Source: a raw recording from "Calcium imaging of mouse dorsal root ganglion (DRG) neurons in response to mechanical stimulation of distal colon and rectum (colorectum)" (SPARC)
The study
Colorectum, spinal nerves and attached T12 to S1 DRGs are kept alive ex vivo in 32-34°C Krebs solution. The colorectum is stimulated by distension (15 and 60 mmHg), mucosal shear flow, then chemicals, while whole ganglia are imaged. The aim is to characterise the chemosensitivity of colorectal afferents and locate them among thoracolumbar and lumbosacral DRGs.

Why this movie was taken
One of many recordings across ganglia, mice and stimuli; not selected for its content. T12 DRG, male mouse 20200320, 22.8 weeks, zymosan group (treatment not detailed in the record). The file name suggests graded distension, probably steps from 15 to 60 mmHg; onset times are not recorded. VGLUT2 neurons express GCaMP6f (brighter when calcium rises). Widefield. Top: fluorescence as deposited, reduced in size. Bottom: same field, aligned, showing each spot's rise over its baseline relative to its surroundings (black none, white 4%), lightly smoothed in space and time. It hides field-wide changes; focus shifts, movement or debris can also light it up, and rings or crescents are probably dust. 175 frames, 0 to 34.8 s, one frame in 12 kept, so brief events can be missed. Scale not recorded; the record's frame rate does not fit this file.

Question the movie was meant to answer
Do any neurons in this ganglion change their calcium signal during the recording, and if so, where and when?

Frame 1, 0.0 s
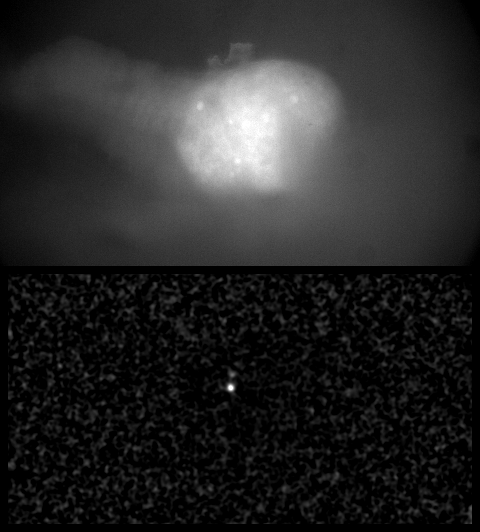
This T12 dorsal root ganglion houses the cell bodies of sensory neurons, including some that innervate the colorectum, packed among satellite glia and fibre bundles. Each neuron sends one axon branch to the periphery and another to the spinal cord. In colorectal afferents, stretch of the gut wall opens mechanosensitive channels in the endings, and spikes travel up the nerve. Spikes that invade the soma open voltage-gated calcium channels, and GCaMP6f brightens as calcium enters, then dims over hundreds of milliseconds or more as calcium is cleared. Distension, probably stepped from 15 to 60 mmHg, would test which neurons here are driven by gut stretch.

The ganglion glows broadly from resting GCaMP6f, blurred by out-of-focus cells, with a nerve or root leaving one side. One cell-like spot in its interior is already well above its own baseline and coincides with a small bright point in the raw image, so a neuron there probably has raised calcium as recording begins. A fainter patch beside it could be a neighbour or a process. Other bright somata do not stand out in the change map, so their brightness probably reflects expression or steady resting calcium. With stimulus onset unknown, this early signal could be spontaneous firing or a response already under way.

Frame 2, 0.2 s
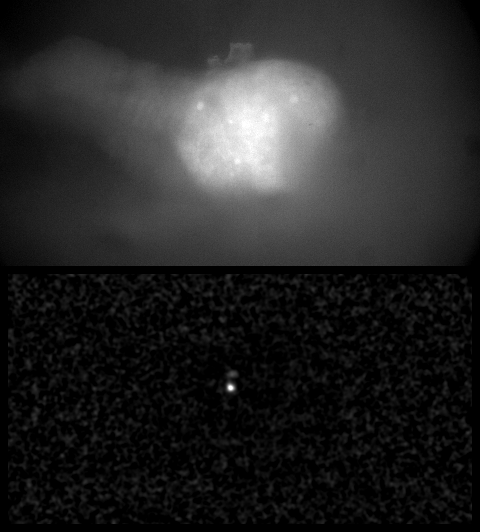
The interior neuron still holds its calcium above baseline 0.2 s on, and no other soma has joined it. Its spot in the change map is about as bright and compact as before. That fits either continued firing or the slow tail of an earlier burst, since clearing calcium from a soma and its release from GCaMP6f usually take longer than this. The map's ceiling at 4% could also hide a small rise or fall.

The fainter patch beside it has persisted while the surrounding speckle changed, so it is less likely to be noise, although temporal smoothing links these two frames. It is separated from the bright spot by a darker gap, which favours a second, weakly active or deeper neuron over simple blur from the first, but a process of the same cell remains possible.

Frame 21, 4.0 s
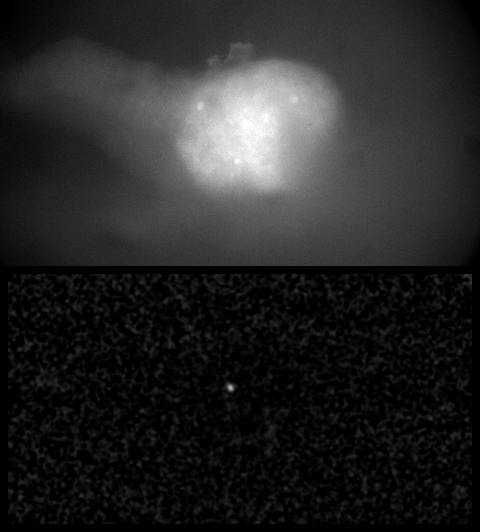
The interior neuron keeps its calcium on a plateau for almost three seconds and then begins to recover, so it probably went on firing before its spikes tapered off. It stays about 6 to 8% above its surroundings until about 2.8 s and falls to about 4% by 4.0 s. The raw signal is not saturated and shows the same plateau, so the change map's 4% ceiling does not create it. Other bright somata stay flat, which argues against a focus shift or general bleaching.

A held level followed by a fall lasting seconds is hard to explain by one short burst, because single-spike transients in mouse DRG somata usually return to baseline within 1 to 2 s (PMC6513768). Sustained spiking that thins out is the simpler reading, though slow clearance of a large load by pumps, endoplasmic reticulum and mitochondria could add to the tail.

The fainter neighbour is probably a separate neuron. It starts near 2%, dips within the first second, recovers partly around 1.4 to 2.4 s and sinks into the noise by about 3 to 3.6 s, a course that does not follow the interior cell's plateau. In the shear recording of this same field, the same place brightens strongly while the interior neuron stays silent.

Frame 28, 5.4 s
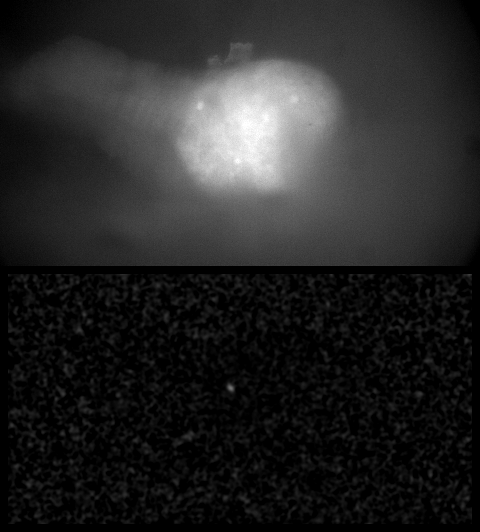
The interior neuron goes on lowering its calcium, and no new burst interrupts the fall. It drops from about 4% to about 2.6% above its surroundings between 4.0 and 5.4 s, still clearly above the speckle. This slow decline fits a soma clearing the rest of a large calcium load, or sparse spikes that slow the return to baseline. GCaMP6f cannot separate these at this sampling.

Another cell may be starting to fire at the ganglion's margin, where a weak signal begins at about 4.8 s and looks like an elongated streak by 5.4 s. It is barely above noise here and matches no distinct cell in the raw image, so on this interval alone edge movement could explain it. However, the same place also brightens in the shear recording of this field, which makes a dim or out-of-focus neuron more likely than noise. No strong recruitment of further neurons is visible in this focal plane.

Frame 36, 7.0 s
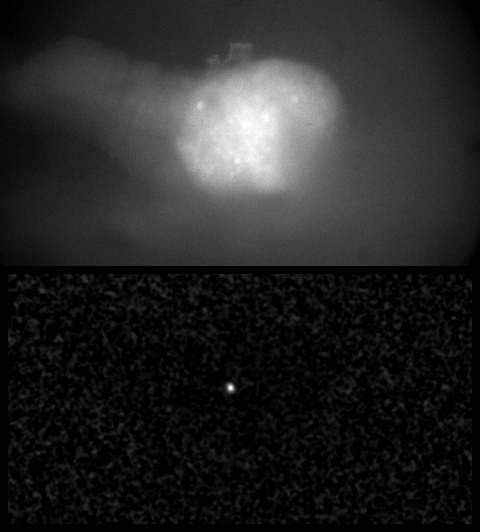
The interior neuron has fired again: its calcium, which had been falling, turns upward after about 5.6 s, rises from roughly 2.4% to over 5% by 6.4 s and is still creeping up at 7.0 s. Its small bright point also re-emerges in the raw image, while the other bright somata stay flat, so a focus shift is unlikely. The steep part takes under a second, much faster than the preceding fall, as expected when spikes admit calcium faster than the soma can clear it, and the continued climb suggests that firing goes on. This repeated activity could be spontaneous bursting or renewed drive from the gut wall. Without a pressure record, it cannot be called a distension response.

The faint neighbour stays at baseline through this second rise, which argues against blur or a process of the interior cell.

A neuron at the ganglion's margin is probably active too. Its signal tightens into a rounder, stationary spot, peaks at about 3 to 4% around 6.0 to 6.2 s and is nearly gone by 7.0 s. The ganglion moves only minutely at this time, and the same spot lights up in the shear recording, so a brief calcium transient in a dim or deep soma fits best. It begins before the interior cell's upturn and fades while that cell is still high, so the two overlap without sharing a time course.

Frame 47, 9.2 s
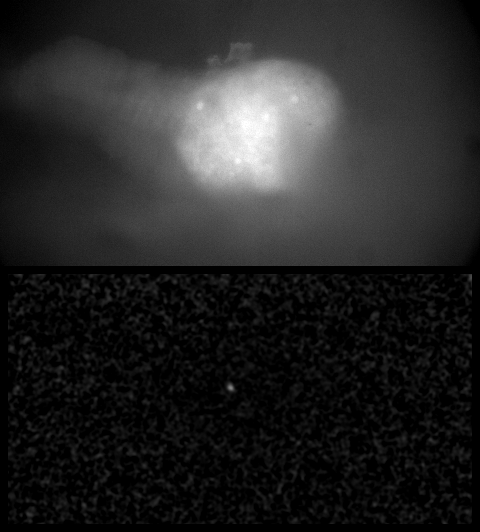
The interior neuron reaches the top of its second calcium rise and then recovers, so this bout of firing probably lasted about two seconds before tapering. It peaks at about 6.5% around 7.4 to 7.6 s, begins to fall by about 7.8 s and is at half its peak by 9.2 s, while its point in the raw image fades back into the surrounding glow. Other bright somata stay flat, which again argues against a focus shift.

The climb is faster than the fall, as when spikes load the soma and extrusion and buffering then clear it. The first decline was similarly slow, so slow clearance may be a property of this cell. Sparse trailing spikes could also prolong it, since single-spike transients in DRG somata usually end within 1 to 2 s (PMC6513768).

T12 afferents reach the colon through the splanchnic pathway, whose muscular afferents adapt faster to a held distension than pelvic ones (PMC6288476). Two rises with recovery between them could therefore be brief responses to successive stretch steps, which lasted 5 s each in a related preparation (PMC6513768). Spontaneous bursting remains equally possible. Neither the faint neighbour nor the marginal spot has returned, and no other soma has been recruited.

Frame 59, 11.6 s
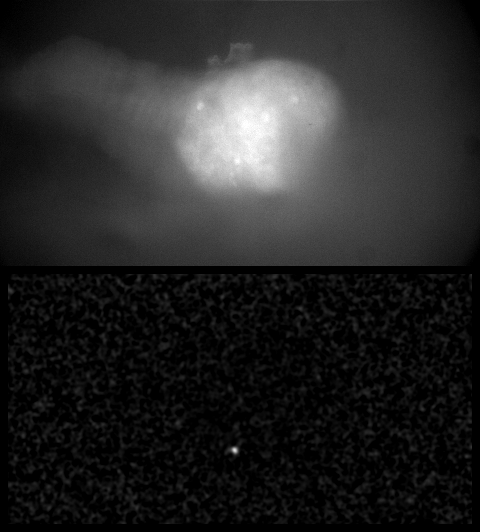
A second strongly active neuron, near the ganglion's edge and well away from the first, has begun firing. Its calcium starts to rise at about 10.8 to 11.0 s and climbs steadily to about 5 to 6% above its surroundings by 11.6 s without levelling off, as expected of spikes opening calcium channels in the soma. Its compact spot holds one position while rising and does not match the nearest bright resting soma, which suggests a neuron with low resting fluorescence. A faint tail makes the spot slightly elongated in the raw image, perhaps from a process or overlapping tissue. The ganglion's own movement here is too small to produce the change.

The interior neuron meanwhile sinks to about 1% or less by 10.8 to 11.6 s, with no new burst. The end of its decay just overlaps the edge neuron's onset, so their strong phases follow one another rather than coincide. If both respond to gut distension, they would need different thresholds or latencies; independent spontaneous firing explains the sequence equally well.

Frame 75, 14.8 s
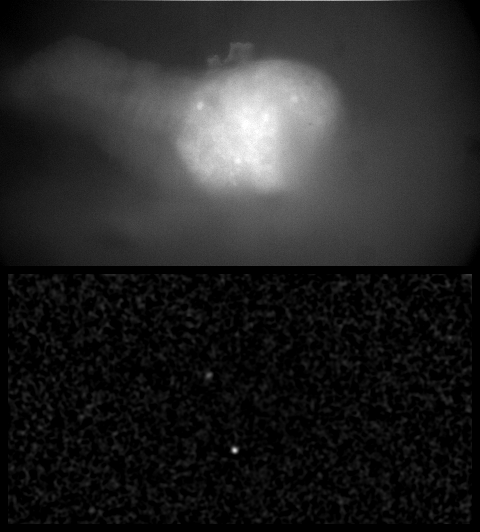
The neuron near the ganglion's edge completes its calcium rise and begins to recover, so its firing has probably slowed. Its signal climbs for about two seconds to a peak of about 9.5% near 13.0 s, then falls without a long plateau to about 8% by 13.8 s and 6% by 14.8 s. The slow build suggests a train of spikes rather than one short volley. The spot holds its place and the faint tail disappears, which makes a real somatic calcium transient convincing.

Another neuron has probably begun firing toward the nerve side. A weaker, compact signal starts at about 14.4 s and reaches 2 to 3% by 14.8 s, close to a bright resting soma but offset from it. It lies several cell widths from the interior neuron, so it is not renewed activity of that cell, and the same place brightens and then decays in the shear recording of this field. Activity remains sparse and staggered, with no synchronous recruitment that would point to a shared distension step.

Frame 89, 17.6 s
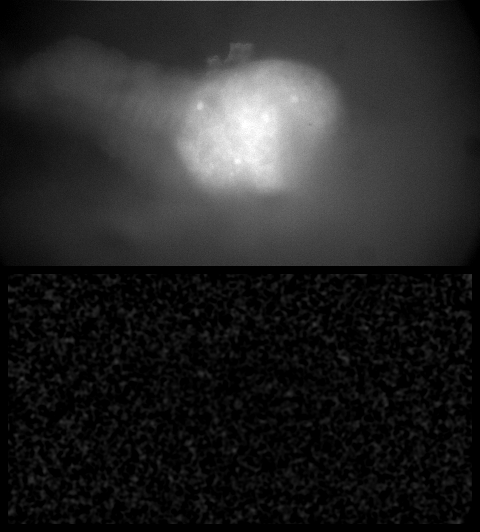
The two neurons active at 14.8 s have now cleared most of their calcium, leaving the ganglion almost quiet in this focal plane. The neuron near the edge falls steadily from about 6% at 14.8 s to a faint remnant of about 1% at 17.6 s, not quite at baseline. With its fixed position, its rise of about two seconds and its fall over more than four, it has the shape of a somatic transient, probably a spike train followed by tapering and clearance.

The weaker nerve-side neuron keeps rising to a peak of 3 to 4% at about 15.6 s and is down to about 1% by 17.6 s. It rose while the edge neuron fell, which argues against a shared focus shift and supports separate firing. Its place is far from the interior neuron and is active again in the shear recording, so a further neuron is the best reading. Its smaller signal probably reflects fewer spikes or a deeper, blurred soma. A very faint patch flanks it from about 16.2 s, too weak to separate a process or neighbour from noise. The activity overlapped but was not synchronous, so no common distension drive is evident.

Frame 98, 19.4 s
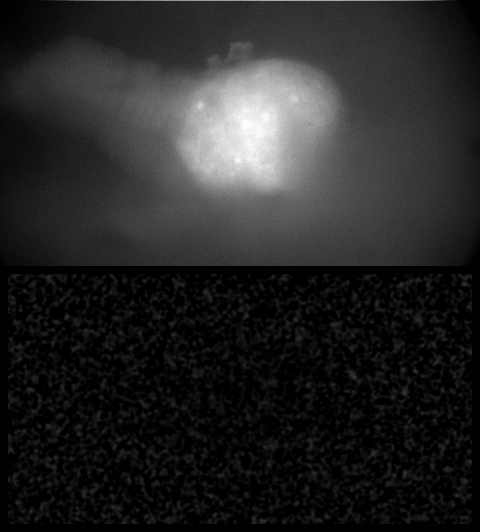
The ganglion becomes fully quiet between 17.6 and 19.4 s as the edge neuron clears the last of its calcium. That cell keeps a remnant of just under 1% until about 18.6 s and is at baseline by about 19 s, while the nerve-side signal is gone by about 18 s. No soma starts a new resolvable rise, and by 19.4 s the change map holds only speckle, no stronger over the ganglion than over the surrounding bath.

The interior neuron has now gone more than 13 s without a new burst since its second rise began. That makes a regular rhythm of roughly six seconds unlikely, and leaves irregular spontaneous firing or a stimulus that has since changed. Single spikes, deep cells or a rise shared across the whole ganglion could still escape this map, so silence here does not show that gut afferents are inactive.

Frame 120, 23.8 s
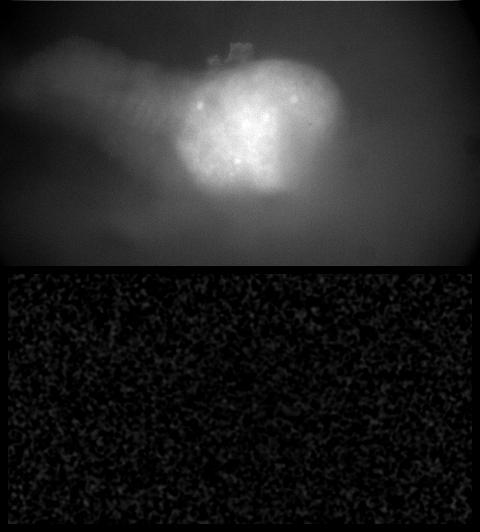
The ganglion remains quiet from 19.4 to 23.8 s, with no neuron in this focal plane raising its calcium enough to resolve. The change map shows only shifting speckle over ganglion, nerve and bath alike, and the interior and edge neurons stay at baseline. Their earlier transients took several seconds to clear, so another burst of that size would almost certainly have been caught here, though a few spikes or a deep cell could still be missed.

The silence has now lasted about five seconds since the edge neuron's last remnant cleared, after almost nineteen in which at least one cell was usually raised. The edge neuron has shown only one bout of firing, so repetitive bursting is not evident in it. Any drive on these cells may have ended, or they may have adapted, but irregular spontaneous firing would also leave such gaps. A distension held throughout this interval would have to be one that these neurons do not follow with sustained, resolvable firing.

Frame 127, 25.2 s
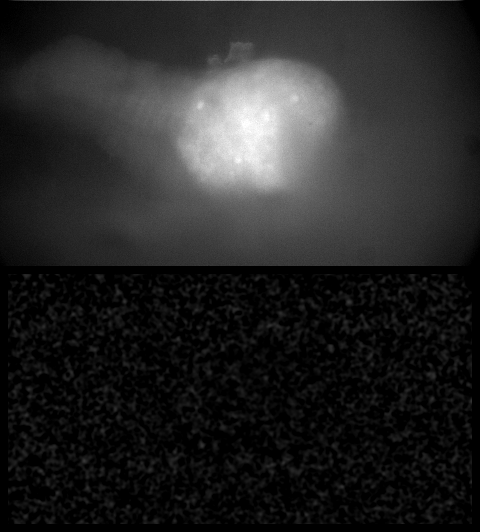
The ganglion stays quiet in its calcium from 23.8 to 25.2 s, but the tissue itself starts to move. At about 25.0 s the whole ganglion shifts suddenly by roughly half a percent of its width, and its cells become slightly softer. The bright somata move together and keep their brightness, so this is mechanical rather than neuronal. Gut movement, a pressure change pulling on the nerve, or bath flow could each cause it.

The interior and edge neurons remain at baseline, extending the silence to roughly six seconds. A faint speck lingers at the ganglion's margin, on the side away from the nerve, from about 24.8 to 25.2 s. It is no brighter than other grains and appears as the tissue shifts, so it does not count as firing. The cells' earlier bouts rose clearly within about a second, so none of that size has become visible here. The longer gap fits drive that has ended, adaptation or irregular spontaneous firing, and does not separate them.

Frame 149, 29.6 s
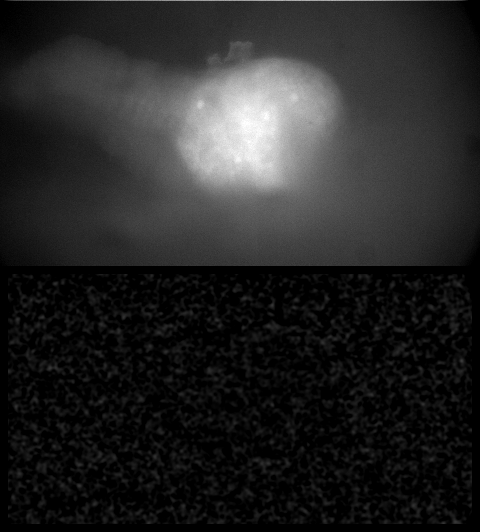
The ganglion stays quiet from 25.2 to 29.6 s, with no neuron in this focal plane showing a resolvable calcium burst. The interior and edge neurons remain at baseline, stretching the silence to about eleven seconds, and the faint speck at the margin has gone without growing or decaying slowly.

The tissue keeps creeping in the same direction until about 29.4 s, by which time it has moved a little under 1% of the ganglion's width, and it looks slightly softer. A thin arc along the ganglion's outer margin, clearest from about 28.0 to 29.4 s, follows the tissue outline, and small rings appear inside it as the ganglion slides behind fixed dust. Both are effects of movement rather than of firing. A slow creep could come from gut movement, changing distension pulling on the attached nerve, or bath flow, so it does not mark a stimulus. If it reflects stretch of the gut, it has not visibly recruited any neuron here so far, though the softening makes weak responses harder to detect.

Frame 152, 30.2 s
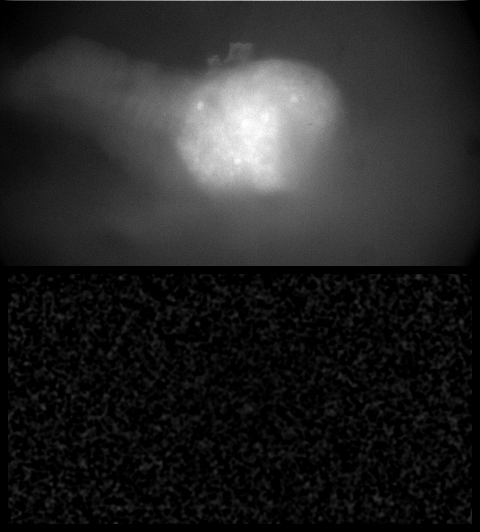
The ganglion stays quiet from 29.6 to 30.2 s, with no neuron in this focal plane raising its calcium above the speckle. The interior and edge neurons remain at baseline, so the silence now exceeds eleven seconds.

The tissue itself springs back: between 29.6 and 29.8 s the ganglion and its bright somata return together close to where they were before the creep, and the somata look a little crisper. The marginal arc vanishes with the return, and no round, slowly decaying soma signal replaces it, so the arc came from movement rather than firing. A sudden release after a slow creep could mean that gut or nerve tension was relieved, but an adjustment of the bath or tissue would look the same. If it marks a distension step, no resolvable response has followed within this interval, which is too short to exclude a late one or a small number of spikes.

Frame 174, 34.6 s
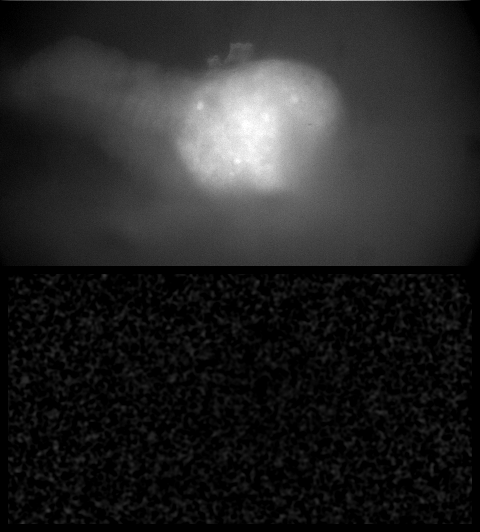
The ganglion stays quiet from 30.2 to 34.6 s, with no neuron in this focal plane raising its calcium above the speckle, which is no stronger over the ganglion than over the bath. The bright resting somata keep their places, so the tissue has settled. If the movement that began at about 25 s or the spring back before 30 s came from a change in distension, no resolvable response has followed within almost ten and five seconds respectively, longer than the active cells needed to reach their peaks.

The silence now lasts about 16 s, almost as long as the active period before it. Over the recording, the interior neuron was raised at the start and rose again, the edge neuron rose once, and three weaker sites, beside the interior cell, at the margin and toward the nerve, each probably added a brief transient. This sparse, staggered activity fits either a few afferents whose drive ended or adapted, or irregular spontaneous firing. Without pressure timing, none can be identified as a colorectal afferent, and single spikes, deep cells or ganglion-wide changes remain untested.

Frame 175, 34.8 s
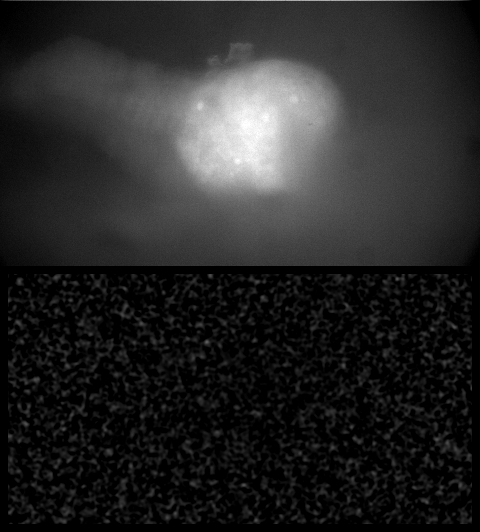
The ganglion ends the recording quiet, with no neuron in this focal plane raising its calcium between 34.6 and 34.8 s. The speckle grows a little stronger, but equally over ganglion, nerve and bath, so it is not neuronal; the temporal smoothing probably has fewer frames to average at the end of the file. The interior and edge neurons stay at baseline, and the bright resting somata keep their places.

A burst beginning in these last 0.2 s could not be recognised, because the earlier rises took up to about a second to become clear. The final frame therefore adds nothing for or against a late distension response, and the choice between drive that ended, adaptation and irregular spontaneous firing stays open.

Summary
VGLUT2 sensory neurons in this T12 ganglion send axons to the periphery and spinal cord. Spikes that reach a soma open calcium channels and brighten GCaMP6f; pumps and internal stores then restore baseline. One interior neuron had raised calcium at 0.0 s, held about 7% until about 2.8 s and was recovering by 4.0 s. It rose again from about 5.6 s, peaked near 7.5 s and was down to about 1% by 10.8 s. A second neuron near the ganglion's edge rose from about 10.8 s, peaked at about 9.5% near 13.0 s and cleared by about 19 s. Three weaker sites were each active briefly: beside the interior cell from 0.0 to about 3 s, at the margin from about 4.8 to 7 s, and toward the nerve from about 14.4 to 18 s. From about 19 to 34.8 s no resolvable response appeared, only tissue movement of under 1% of the ganglion's width from about 25 to 29.8 s. Rises and falls over seconds fit spike trains that taper off, whether driven from the periphery or spontaneous. All times are provisional because the recorded frame rate does not fit the file.

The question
Yes: two neurons clearly changed their calcium, and three more probably did. The interior neuron was active at 0.0 s and again from about 5.6 to 10.8 s (frames at 0.0 and 7.0 s), the edge neuron from about 10.8 to 19 s (frames at 11.6 and 14.8 s). The weaker neighbour, margin and nerve-side signals are small, but the shear recording of the same field lights up the same three places at other times, so they are probably neurons. The frames at 23.8, 25.2 and 34.8 s show quiet. The movie answers where and when for strong events, but only partly for the whole ganglion, because deep cells, single spikes and shared changes could escape. It cannot show that distension caused any response.

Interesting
1. The active neurons were not the brightest resting cells. The interior neuron's point is visible in the raw image at 0.0 and 7.0 s but lost in the glow at 17.6 s, while three bright somata stayed flat within about 0.5%. Bright somata may simply express more sensor or hold high resting calcium. Fairly sure of the observation; test by adding a calcium-independent marker, then stimulating the nerve to see whether bright cells can respond.

2. The interior and edge neurons were active here but silent in the shear recording, whereas the three weaker sites were active in both. The first two could be stretch-sensitive. Afferents responding to both stretch and mucosal stroking are reported for the pelvic but not the splanchnic pathway that serves T12 (PMC6288476), so the other three may instead fire spontaneously, or shear flow may also stretch the gut. Sure of the overlap in position, unsure of the cause; test with synchronised pressure records, repeated stimuli, an unstimulated recording, and nerve block between gut and ganglion.

3. The interior neuron rose twice within seconds, then stayed silent. This could be irregular spontaneous firing, or brief responses to successive steps followed by adaptation, since splanchnic muscular afferents adapt faster than pelvic ones (PMC6288476). Sure of the second rise, unsure of its cause; test by aligning the rises with recorded 5 s pressure steps, as used in a related preparation (PMC6513768).

